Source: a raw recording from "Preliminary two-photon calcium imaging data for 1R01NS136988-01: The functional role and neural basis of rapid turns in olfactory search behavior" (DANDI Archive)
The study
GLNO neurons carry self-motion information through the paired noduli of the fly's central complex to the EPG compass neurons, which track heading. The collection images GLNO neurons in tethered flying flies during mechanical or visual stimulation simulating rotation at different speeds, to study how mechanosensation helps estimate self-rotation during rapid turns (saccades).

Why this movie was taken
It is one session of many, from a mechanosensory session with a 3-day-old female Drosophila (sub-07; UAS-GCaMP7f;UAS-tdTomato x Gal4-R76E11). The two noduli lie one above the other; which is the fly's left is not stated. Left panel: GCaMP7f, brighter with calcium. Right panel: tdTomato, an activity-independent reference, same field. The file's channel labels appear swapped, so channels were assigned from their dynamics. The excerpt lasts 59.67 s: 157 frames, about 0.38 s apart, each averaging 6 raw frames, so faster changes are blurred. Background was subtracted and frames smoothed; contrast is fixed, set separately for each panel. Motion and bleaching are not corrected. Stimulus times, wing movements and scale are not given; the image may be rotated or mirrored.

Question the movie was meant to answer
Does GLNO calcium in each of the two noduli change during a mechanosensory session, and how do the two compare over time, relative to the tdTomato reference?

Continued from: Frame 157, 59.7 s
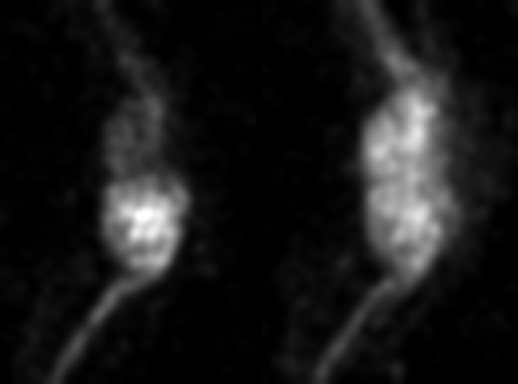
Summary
GLNO neurons bring self-motion signals into the paired noduli, each mainly to its own side (PMC6283239). Their targets there include PEN neurons (PMC9477501), which shift the EPG heading estimate, so the left-right difference in GLNO drive can signal turning. Here the two sides mostly alternated. The lower nodulus was active at 0.0 s and the upper by 1.1 s; the lower returned at 6.1 s and the upper led by 8.8 s. Similar exchanges continued throughout, with leads lasting from under half a second to about 5 s. Long lower-side signals ran from about 21.8 to 24.9 s and 40.2 to 42.8 s, rapid strong bursts alternated from 26 to 31 s, and the last switch put the lower side on top at 59.7 s.

Some reversals took one 0.38 s interval (11.5 s), while others passed through balance (35.2 s). Both sides were quiet near 10.3 s and both strongly active at 21.4 s. Loss of activity on one side often failed to excite the other. This probably reflects graded, opposed drive over partly shared input rather than a strict toggle. PEN neurons also synapse back onto GLNO in the noduli (PMC9477501), so terminal calcium may include their feedback.

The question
The movie answers this partly. It clearly shows that GLNO calcium changes in both noduli, mostly in opposite directions (correlation about -0.6): lower high and upper low at 0.0 and 59.7 s, upper leading at 11.1 and 45.9 s. The relation is imperfect, because both can be low (10.3 s) or high (21.4 s) together. The tdTomato channel follows calcium in each nodulus with a nearly fixed ratio, the same on both sides despite different label strength, so most of its swing is GCaMP light leaking in. With that leak removed the reference varies by only 5 to 8%, so movement cannot explain the switches; a simple GCaMP/tdTomato ratio would understate them. Other flies, in both mechanosensory and visual sessions, also alternate, so alternation alone does not identify mechanosensation. Without stimulus or wing data, the movie cannot show whether mechanosensation, steering or both drive the switches.

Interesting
1. Several abrupt upper-side onsets come with a brief tissue shift: the lower neurite fades in tdTomato and another fibre or spot appears (10.7, 20.3, 39.4, 58.5 s). Others do not (1.1, 8.4 s), and one lower burst does (15.7 s). The fly may move as a turn signal starts, or the stimulus may push the brain. The association is moderate and its cause unknown. Volume imaging with wing tracking would test it.

2. The lower nodulus peaks higher, in the same branched core, although it holds only about half the upper side's tdTomato once leak is removed. Overall label does not explain it; stronger drive or focal plane might. Within the lower arbor the core is also where labelled axons are dense, so local density may set the pattern. Reversing the stimulus direction and imaging volumes would help.

3. The lower neurite often stays bright after its terminals dim (0.8, 50.9 s), with half-decay times of about 0.9 s or more against 0.3 to 0.7 s in the arbor. Slower calcium clearance is likely. Where the two fell together, near 25 and 45 s, the focus had slipped. Faster imaging at fixed depth, with voltage imaging, could separate clearance from continuing spikes.

